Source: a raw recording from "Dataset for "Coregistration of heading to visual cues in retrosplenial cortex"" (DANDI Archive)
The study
The authors ask how retrosplenial cortex aligns the sense of heading with visual landmarks. Awake, head-fixed mice are imaged by two-photon microscopy inside a round, air-floated chamber with wall cues, while heading relative to the wall changes.

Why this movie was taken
It is one of many recordings across mice, cue layouts and ways of rotating, and was not chosen for what it shows. A motor turns wall and floor around a female mouse; the wall pattern (stars and bars) repeats every 180 degrees. It is from the first rotation block, lit according to the protocol. One greyscale panel shows GCaMP6s in excitatory neurons (Slc17a7-Cre); brightening reports calcium rises from firing. Clip: 0 to 59.6 s, 150 frames, about 0.4 s apart, each averaging 4 raw frames (timed at 10 frames/s as in the paper; the file states about 20). Pixels 1.36 µm, field about 650 µm. Heading starts at 116 degrees and advances about 20 degrees/s; full turns end at 18.4, 36.9 and 55.1 s, half turns fall near 9, 27.5 and 46 s. Cue positions were not recorded. Sideways motion is corrected; focus shifts remain. Contrast is fixed; the view may be rotated or mirrored.

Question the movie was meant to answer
Does the activity of individual neurons relate to heading, and does it differ between the two matching halves of the wall?

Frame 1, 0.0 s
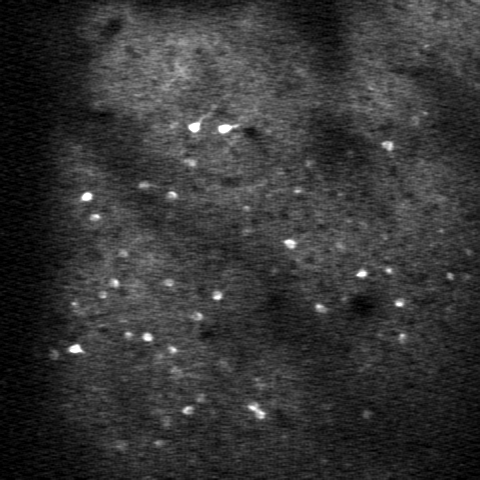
This is a sheet of excitatory neurons in retrosplenial cortex, a region that receives visual input and heading signals from the anterior thalamus and is thought to tie one to the other. When a neuron fires, calcium enters through voltage-gated channels and binds GCaMP6s, which brightens quickly but fades over a second or more, so each signal trails the spikes and, at about 20 degrees/s, smears over tens of degrees of heading.

The mouse's head is fixed while wall and floor turn, so vision and the moving floor signal rotation without matching vestibular input. Because the wall repeats every 180 degrees, a cell driven only by the view should respond twice per turn, about 9 s apart; a cell that also tracks absolute heading could favour one half.

At 116 degrees, a few dozen somata roughly 10-15 µm across stand out from dim neuropil, the mesh of labelled dendrites and axons, while most neurons stay near background, consistent with sparse firing. Two adjacent cells are bright enough to reveal a process leaving each soma, probably a dendrite. Dark bands and spots are probably blood vessels or their shadows. One frame cannot separate firing from high resting calcium or strong expression; only changes across turns can.

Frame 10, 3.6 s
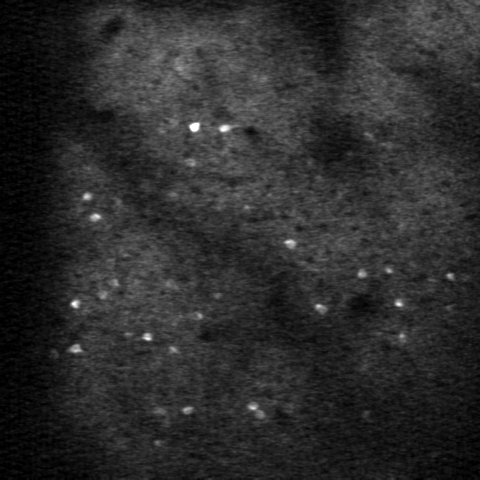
Different neurons take turns being active as heading advances about 70 degrees, to roughly 186. Near the field's edge, a faint soma brightens from about 1.2 s, is bright by 2.0-2.4 s and remains so, which points to a burst of spikes loading it with calcium. Others change at other times: one in the same patch is strongest near 0.8 s, while one across the tissue swells until about 2 s and has lost half its signal by 3.6 s. Several cells bright at the start decline smoothly over 1-3 s. This is what GCaMP6s does when firing stops and calcium is pumped out, so their spikes probably came before or around the first frame.

The whole field is somewhat dimmer at 3.6 s, which adds to the fading, but it cannot explain neighbours moving in opposite directions. The adjacent bright pair stays lit, from sustained firing or high baseline fluorescence. The staggered timing fits heading or view tuning, but spontaneous firing would look the same until these headings recur.

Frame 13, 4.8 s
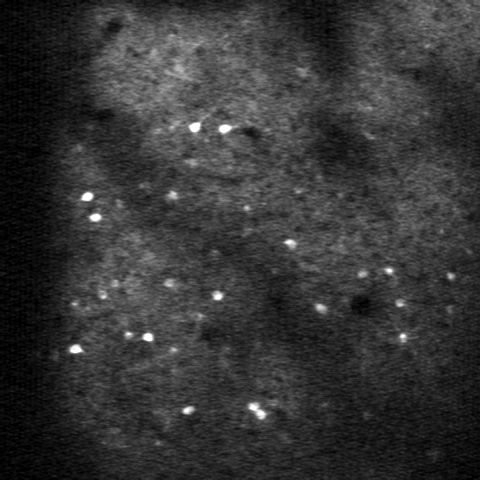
A larger group of neurons becomes active together as heading moves from about 186 to 210 degrees, while a few others fall silent. One soma rises steadily from barely visible to bright over the 1.2 s, the ramp expected if repeated spikes load GCaMP6s faster than calcium is cleared. Two neighbouring somata near the field's edge brighten in sequence, the lower by 4.0 s and the upper by 4.4-4.8 s. Several scattered cells, including a touching pair, jump mainly at 4.8 s. Another edge soma, bright until 4.0 s, fades to a faint spot by 4.8 s, probably because its firing stopped.

The shared late jump could reflect common input, such as a view entering sight or a change in arousal or movement. A focus shift may contribute, since the neuropil also looks brighter and sharper, but it fits the gradual ramp less well. One of the two steadily lit cells brightens too, so high baseline fluorescence alone probably doesn't explain its signal.

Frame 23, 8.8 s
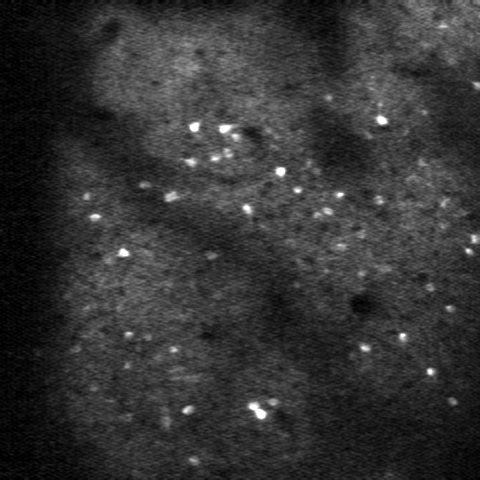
The active ensemble turns over as heading advances from about 210 to 288 degrees: one set of neurons falls quiet while others start firing. By 5.6 s a central group, including several small somata below the bright pair, has lit up from near background. Most stay lit for about 3 s, which suggests continued firing, although slow GCaMP6s decay prolongs the signal. One cell among them peaks near 6.8 s and fades by 8.8 s. Others join later: a soma beside the dark vessel-like area by 7.6 s, and one across the field by 8.0-8.8 s. Meanwhile the upper of the two edge neighbours and several other earlier cells fade over seconds, as expected if calcium is being cleared.

Focus may have shifted around 5.6 s, when the bright pair's processes sharpen, but it cannot easily explain these staggered changes. The sequence fits tuning to different headings or views. The wall view is now nearly back to its opening arrangement, so the next seconds begin the first test of the matching halves.

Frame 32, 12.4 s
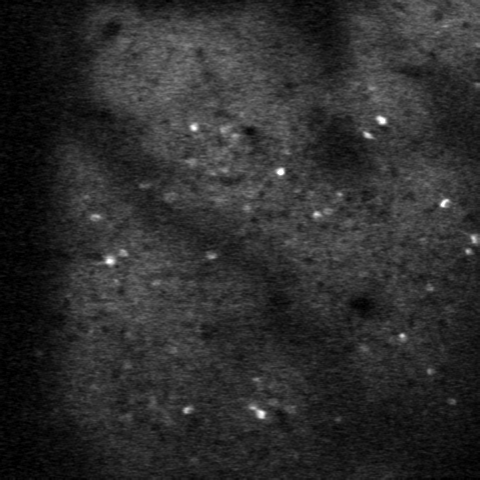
The ensemble that lit up around 210-288 degrees mostly falls quiet as heading advances to about 358 degrees, and a smaller set takes over. The central somata shut down in sequence: the small ones fade by about 10.4 s, then the right cell of the bright pair, the one touching a small dark, probably vascular spot, loses over half its signal between 10.4 and 12.0 s, while its left partner declines more slowly. Across from them, the soma that lit up beside the broad dark area stays bright and a close neighbour joins it by 12.4 s. Two other adjacent neurons trade places: one appears by 9.6 s and is brightest near 11.2 s, with a process visible, as its partner fades. A soma toward the opposite edge lights up abruptly by 10.8 s, and another near the field's centre peaks at 11.2 s and declines.

The field also dims toward 12.4 s, as it did at 3.6 s, about half a turn earlier. Reduced shared drive or dimmer imaging could explain that, but not the opposite changes in neighbours. If the central group follows only the view, it should return near 14-15 s; if it stays silent then but recurs after a full turn, it favours one half.

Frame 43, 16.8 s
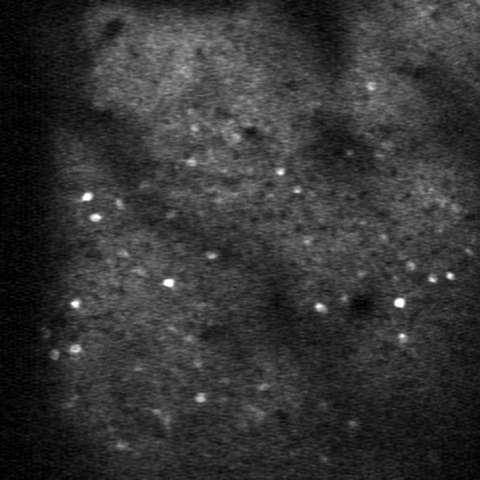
A new ensemble takes over as heading advances from about 358 to 85 degrees, with neurons recruited one after another. In one patch, a soma brightens by 13.2 s and another builds to full brightness by 14.0 s, while a nearby cell fades over about 2 s. Two more join at 14-15 s. One looks like a ring, as expected when GCaMP6s fills the cytoplasm but not the nucleus.

Cells on either side of a dark, probably vascular spot light up by 13.2 and 14.0 s and stay bright, which suggests continued firing. Two near the field's edge join mainly after 16 s. An adjacent pair lit at 12.4 s has faded almost to background. A few somata stay nearly constant throughout, arguing against focus as the main cause.

The central group does not clearly return at 14-15 s, although the view should have repeated. That hints at a preference for one half, but spontaneous or unreliable firing remains possible until the full-turn test near 24 s.

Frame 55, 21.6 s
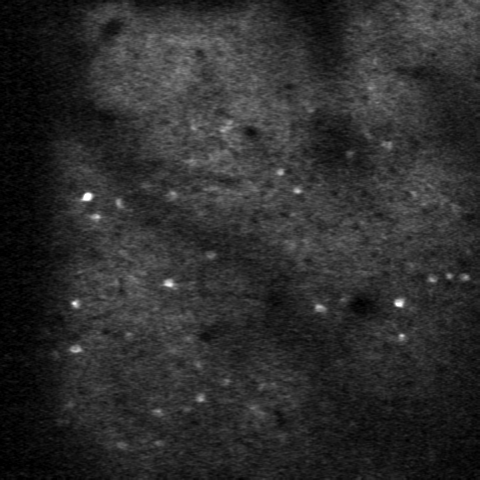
One full turn is complete and the opening headings are coming round again, but the opening ensemble does not return. Of ten clearly active somata at 18.4 s, only four were active at 0 s, about what chance overlap gives, and the set instead resembles that of 14-15 s, so ongoing state outweighs heading here. The clearest event is a burst lasting about 2 s: the right cell of the central pair, dark since about 14 s, rises from 18.8 s, is bright from 19.2 to 20.4 s and fades by 21.6 s, showing a short process that is probably a dendrite. Its rise over about a second and slower decay fit a train of spikes read out by GCaMP6s. Another cell fires up by 19.2 s and fades to a dim level, a third flares near 20.8 s, and one at the far edge joins a lit pair by 21.2-21.6 s. Meanwhile, the lower of an edge pair drops by 17.6 s while its neighbour stays bright.

Several somata stay lit across more than 90 degrees, so they are broadly tuned, firing tonically or have a high baseline. The field dims at 17.6-18.4 s and again by 21.6 s, so dimming is not simply locked to half turns.

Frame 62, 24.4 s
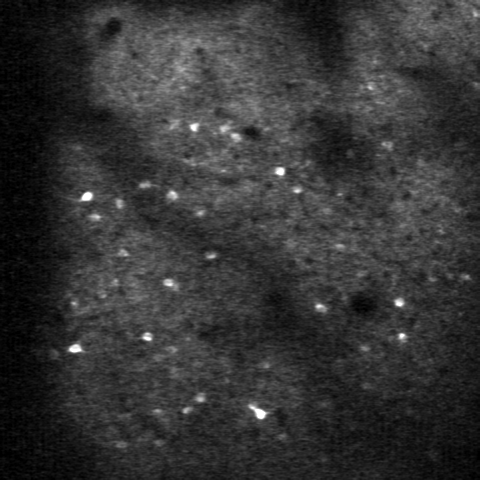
A group of neurons switches on in a near-synchronous wave as heading advances from about 178 to 233 degrees, the range where the central group lit up one turn earlier (5.6 s plus 18.4 s is 24.0 s). In the central patch, the left cell of the pair, a soma below the small vascular spot and a bright cell further along jump mainly at 24.0-24.4 s. Lower down, one neuron rises from 23.2 s to the brightest in the field, filling a short process that is probably a dendrite, and another goes from faint to bright between 23.6 and 24.0 s.

The same heading brings back only part of the earlier wave. About half the cells switching on (7 of 13) also rose near 5.6 s, more than the three or so expected by chance, but the small somata below the pair, the clearest members then, stay dark, and the pair's left cell was already lit at that time. This is partial recurrence, weak evidence for heading and too little to favour one half of the wall. Vessel shadows stay as crisp as before, so focus does not easily explain the jump, nor one edge soma brightening by 23.2 s while the one above it fades and three cells at the opposite edge dim.

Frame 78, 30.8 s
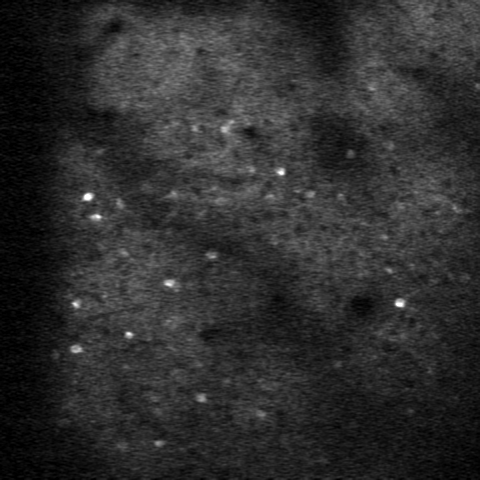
The active ensemble hands over twice, swells in a large wave near 28.4 s and then shrinks as heading advances from about 233 to 358 degrees. The right cell of the central pair switches on between 25.6 and 26.4 s and fades after 28.8 s, while the left cell dims. It was lit continuously over the first 10 s, so it has not repeated a heading-locked onset. In a lower pair, one neuron appears by 26.4 s as its partner falls silent.

The main event comes at 28.0-28.4 s, when clearly active somata rise from about 20 to 40 within a second, including cells around the central patch and across the tissue. Activity also peaked near 8.8 s, at a similar heading (about 290-310 degrees), but largely in other cells, so the match lies in how many neurons fire more than in which ones. Shared input from the view, or a change in arousal or movement, could drive such a wave.

The brightest cell of the 24.4 s wave holds near its peak until 28.8 s, which needs sustained firing, and falls to about a third by 30.8 s. The field dims at 25.2-25.6 s and again by 30.8 s, but opposite changes in neighbours still indicate real firing. Central activity near 33 s will test the matching half.

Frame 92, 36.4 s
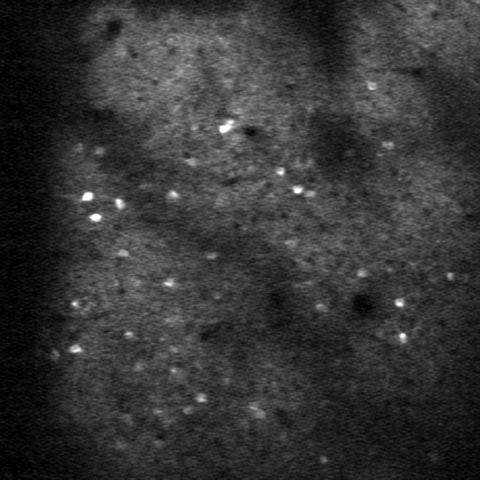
The neurons hand over to a new set as heading advances from about 358 to 106 degrees, while most of the central group stays quiet near 33 s, when the view of the 24 s wave should repeat. The exception is the right cell of the central pair: it relights by 31.6-32.0 s, is brightest near 33.6 s and stays lit to 36.4 s. It also fired at 19-20 and 26-29 s, at quite different headings, so this response follows neither heading nor view in any simple way.

Around the larger dark, probably vascular spot, one soma rises from 31.6 s and two more by 33.6 s. One of these two also switched on at 13.6-14.0 s, close to one turn earlier, a possible repeat, though it fired at other headings in between and before; the other is a different cell from those lit then, and a third cell there has simply stayed bright since 13.6 s. The repeating cell has faded by 36.4 s. In the central patch, a soma appears by 34.4 s and another abruptly by 36.4 s.

The field dims together at 32.4-32.8 and 34.8-35.2 s, so cells that dip then haven't necessarily stopped firing. At 35.2 s the population is at its sparsest so far.

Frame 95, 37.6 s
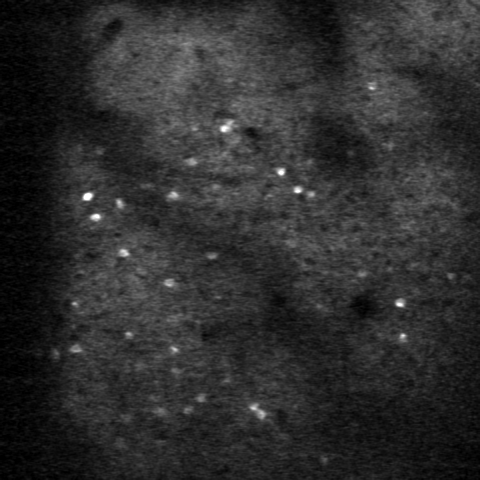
Two turns are now complete, and as heading passes its starting value of 116 degrees (from about 106 to 130) several neurons start firing while others fall quiet. A soma in the upper part of the lower patch jumps from faint to bright between 36.4 and 36.8 s and stays lit, as a short burst loading GCaMP6s would produce. An adjacent pair at the opposite end of the tissue from the central patch brightens over the same 0.4 s and then partly fades, and a small soma between these sites emerges by 36.8 s and holds. The pair's joint rise suggests shared input, though the two bright spots could also be parts of one cell.

At the same heading, 12 of 16 clearly active somata at 37.2 s were also active at 0 s, where chance would give about five. One turn earlier, at 18.4 s, only four of ten were. The starting set therefore partly recurs on this return but did not on the last, which is not what reliable heading tuning predicts.

Meanwhile, the right cell of the central pair, a small spot touching it and several cells around the large, probably vascular spot dim gradually, consistent with calcium clearance. The neuropil also darkens slightly but cannot easily explain the new cells staying bright. The central group's next test comes near 42-43 s.

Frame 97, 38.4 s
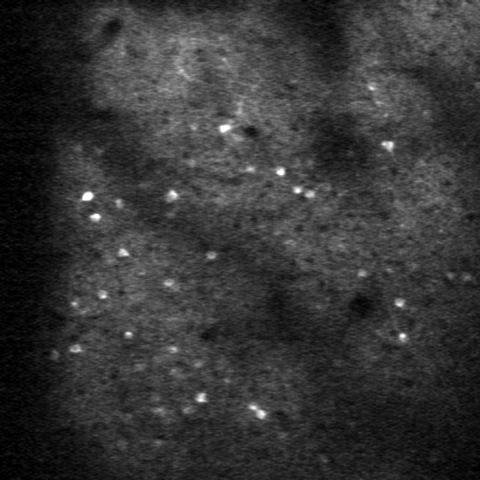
A few neurons start firing as heading advances from about 130 to 146 degrees, although part of this turnover may come from brighter imaging or a small focus shift. The best candidate for real firing is a soma near the lit adjacent pair at the far end from the central patch. It strengthens by 38.0 s, while the field is dim, and is brighter still at 38.4 s, as expected if spikes keep loading GCaMP6s.

Other cells change only at 38.4 s: a soma beside the broad dark vessel-like area jumps from faint to bright, one on the opposite side of the tissue appears from near background, and a small central soma emerges. Bursts could do this, but the whole field also brightens in the same frame. A small spot touching the right cell of the central pair weakens over the same interval, either a fine process clearing its calcium or one slipping out of the plane, while that cell itself stays bright. Whether the new cells stay lit will help separate the two.

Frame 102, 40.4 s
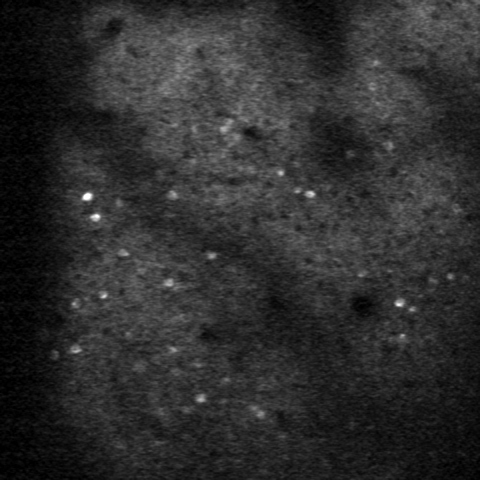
The population goes quiet as heading advances from about 146 to 185 degrees, with most active neurons clearing calcium and few newly firing. The right cell of the central pair, beside the small vascular spot, falls to under half over 2 s, as does the cell by the broad dark vessel-like area. This smooth decline fits GCaMP6s decaying after firing stops, so the latter's jump at 38.4 s may have been real firing. The small central soma has faded by 39.2 s, and the far-end pair also dims.

Other cells hold or gain. The two edge somata and one by the large vascular spot stay bright, probably still firing, and a small neighbour of the latter emerges by 40.0 s. In a touching pair, the left cell fades while the right ends about as bright as it began. Overall dimming adds to the decline but cannot easily explain these differences.

Similar dim phases came at 3.6 and 21.6 s, at nearly these headings, but equally sparse ones near 13-15, 18, 30.8 and 35.2 s came at quite different headings, so a lull here is not specific to this view. The central group's next test follows.

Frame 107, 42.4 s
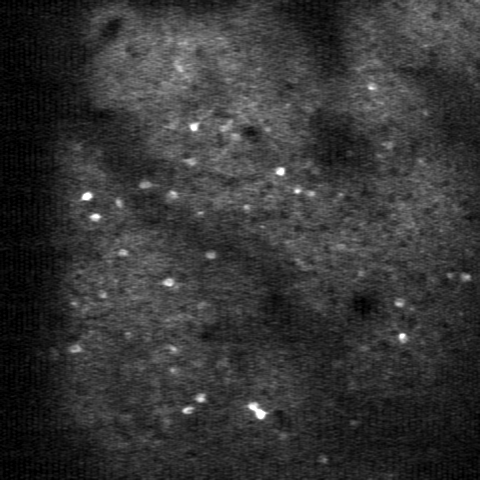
The central group switches on again as heading advances from about 185 to 224 degrees. The left cell of the central pair goes from near background to bright over 42.0-42.4 s, another soma in the patch jumps mainly at 42.4 s, and several fainter neighbours join. The far-end pair rises from near background at 41.2 s to the brightest in the field, a steep ramp that suggests continued firing loading GCaMP6s. A soma by the large, probably vascular spot builds over the same 0.8 s as the cell above it dims.

The match with 24.4 s, one turn earlier, holds for individual cells: 9 of 13 neurons that switch on also did so then, including the left central cell, where about two would be expected by chance. That fits a heading response, but 7 of the 13 also switched on near 36.8 s, when the view and heading differed, and the small somata of the 5.6 s wave are still dark. A core of neurons that joins most population waves would look the same, so a preference for one half of the wall is not established.

The field dips at 40.8-41.2 s and then brightens, which probably adds to the shared jump. It cannot easily explain the touching pair reversing, with the left cell brightening as the right fades.

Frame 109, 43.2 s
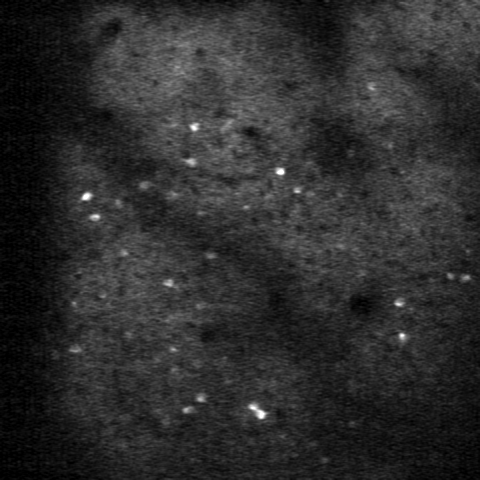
Only part of the central group holds its calcium signal as heading advances from about 224 to 240 degrees, while many fainter neurons fade. Two bright central somata stay lit, and one just below the upper of them gains slightly, which suggests continued firing or calcium not yet cleared. By contrast, a soma lower in the patch drops mainly between 42.8 and 43.2 s, and the small cells beside the small vascular spot sink almost into the neuropil.

Losses this quick and widespread are fast for GCaMP6s, though possible after short bursts. The whole field also dims by about a tenth, which exaggerates them, but vessel shadows and fine background structure stay about as sharp, so a large focus shift is unlikely. Weak members of the 42.4 s wave remain less convincing as new firing than the bright ones.

Some activity is local: beside the large, probably vascular spot, the upper soma brightens by 43.2 s as the lower one dims, and a small cell near the field's edge strengthens. These gains against the general dimming probably reflect real firing.

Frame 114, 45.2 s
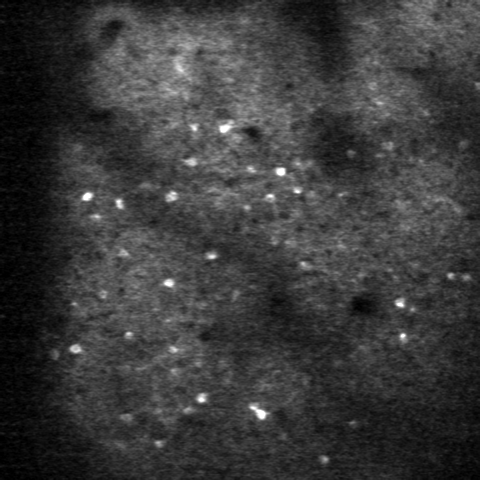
The central group hands over to later-firing neurons, and a large population wave breaks at 45.2 s, as heading advances from about 240 to 279 degrees. A soma near the field's edge builds from faint at 43.2 s to bright by 44.4 s and stays lit, and a central soma emerges from 43.6 s. Both rise while much of the field is dimming, so new firing is likely. The upper soma of the central group and the lower edge neuron end dimmer even though the tissue brightens at 45.2 s, so they have probably slowed or stopped firing.

Between 44.8 and 45.2 s the number of clearly active somata more than doubles, from about 15 to 35. Among them is the right cell of the central pair, beside the small vascular spot. It also switched on near 26 s at a similar heading, but its onsets near 19 and 31.6 s came at about 130 and 15 degrees, so it is not locked to this one.

The neuropil brightens too, and some cells dim and recover with it, so imaging brightness adds to the jump. Yet vessel shadows and background detail are no sharper than before, which favours a shared rise in firing, from common input, arousal or movement, over returning focus. Large waves near 8.8 and 28.4 s came at neighbouring headings.

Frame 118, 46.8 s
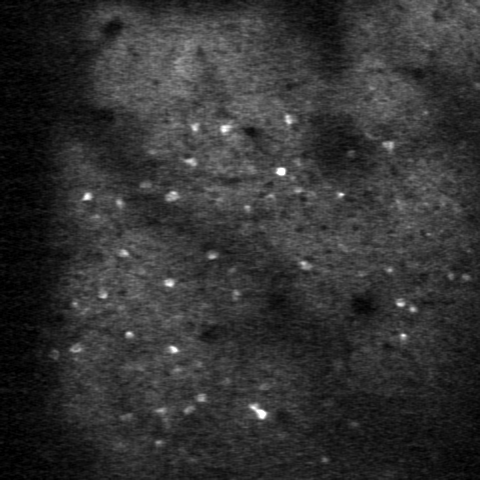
The ensemble hands over again as heading advances from about 279 to 310 degrees, with new cells recruited one by one while earlier responders lose calcium. Beside the broad dark, probably vascular area, a soma barely visible at 45.2 s appears faintly by 45.6 s and builds to bright by 46.4 s, the ramp expected from repeated spikes loading GCaMP6s. A small soma below that area also strengthens, as do one in the lower tissue and a neighbour of the upper cell by the large vascular spot.

Meanwhile, the soma that lit up beside the small vascular spot dims after 45.6 s, and two below the brightest central cell fade stepwise. Neuropil darkens from 46.4 s, so focus may exaggerate these losses but cannot easily explain the gains.

The brightest central cell and the far-end pair stay lit, from continued firing or slow clearance. The view now nearly matches that at the start, yet the newly active cells need another half turn to show whether they follow it.

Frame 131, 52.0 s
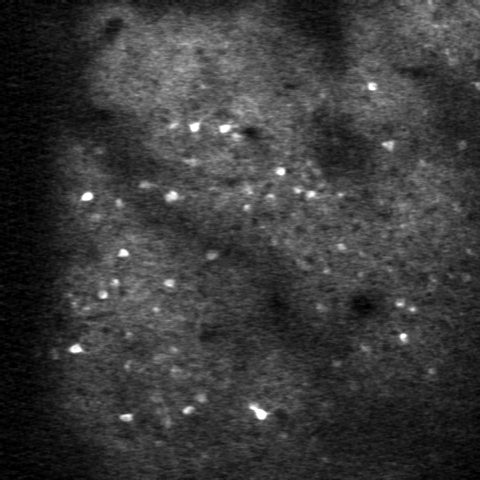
The population sinks into a lull and then re-ignites, including central neurons, as heading advances from about 310 to 53 degrees. Apart from a brief rebound near 48 s, most cells fade until about 50.4 s, when only a dozen or so stand out. By 52.0 s about 40 are bright, among them both cells of the central pair, one filling a thin process, and several lower central cells.

This comes half a turn after the 42.4 s wave, when the view should match, and 14 of the 20 neurons active then are active again, about twice the chance overlap. A view response could do that. But many of the same cells also joined waves at 36.8 and 45.2 s, which are neither a half nor a full turn away, so a core group that fires whenever the population does is at least as likely. The pair's right cell was also lit one turn earlier, near 33.6 s, yet it fired at several other headings too.

The field brightens and the far-end pair dims and recovers with it, which exaggerates the surge. However, a soma near the field's edge is already bright at 51.2 s, while others remain dim, and another bright then has faded by 52.0 s. Several cells lit at 46.8 s stay dim, so the active set has truly changed.

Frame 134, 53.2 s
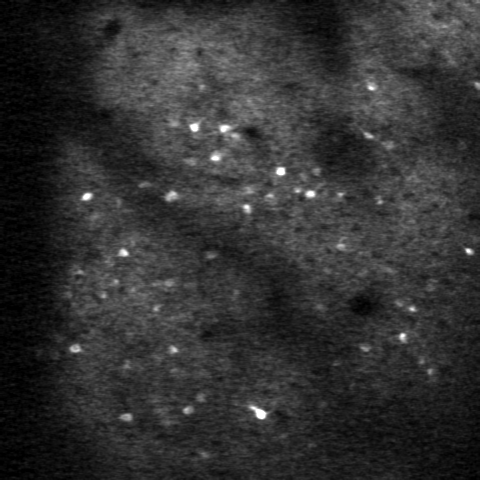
Neurons that ignited by 52.0 s mostly keep their calcium while a few more join, as heading advances from about 53 to 78 degrees. In the central patch, a soma below the pair near the small vascular spot goes from near background at 52.0 s to bright at 52.8 s and holds, as a short burst would produce. At the field's edge another builds over 52.0-53.2 s, suggesting repeated spikes.

Both cells last fired strongly together in the first turn, between about 6 and 12 s, and the central one has been dark since, through passes of the same heading and of the matching view. They therefore return with a particular population state more than with a place in the rotation. The fine pattern of the neuropil between cells also shifts partway back toward its 6-12 s appearance, so a distributed change in activity or a depth shift of a few micrometres may accompany it; such small shifts alter somata of about 10 µm relatively little (PMC7318612).

Several cells across the tissue from this edge soma fade over the same interval. The pair near the vascular spot stays bright, so the 52.0 s surge was probably not only a brief change in imaging.

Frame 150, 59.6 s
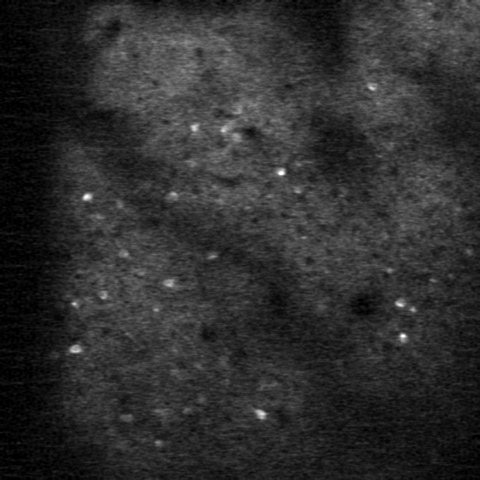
Most neurons recruited near 52 s fall silent and clear their calcium as heading advances from about 78 to 204 degrees, while a smaller set takes over. In the central patch, the lower soma and several neighbours fade between 53.2 and 56.8 s, as expected once firing stops. In the pair near the small vascular spot, the right cell fades almost to background and reappears abruptly at 57.6 s as the left begins to dim, a reversal that focus cannot easily explain.

Beside the large, probably vascular spot, the upper soma emerges by 56.4 s, brightens by 57.6 s and stays lit. Another soma on the pair's side of the tissue peaks near 58 s and then declines, consistent with a short burst.

The population is sparse at 56.8-57.2 and again at 58.4 and 59.6 s, with partial recoveries between, much like lulls at other headings. As heading passes its starting value near 55 s, only 6 of 13 active neurons were active at 0 s, little more than chance. The clip ends just before the central group's next test, near 61 s, with a few repeats between turns but no group that has returned reliably at one heading, and the two halves of the wall remain undecided.

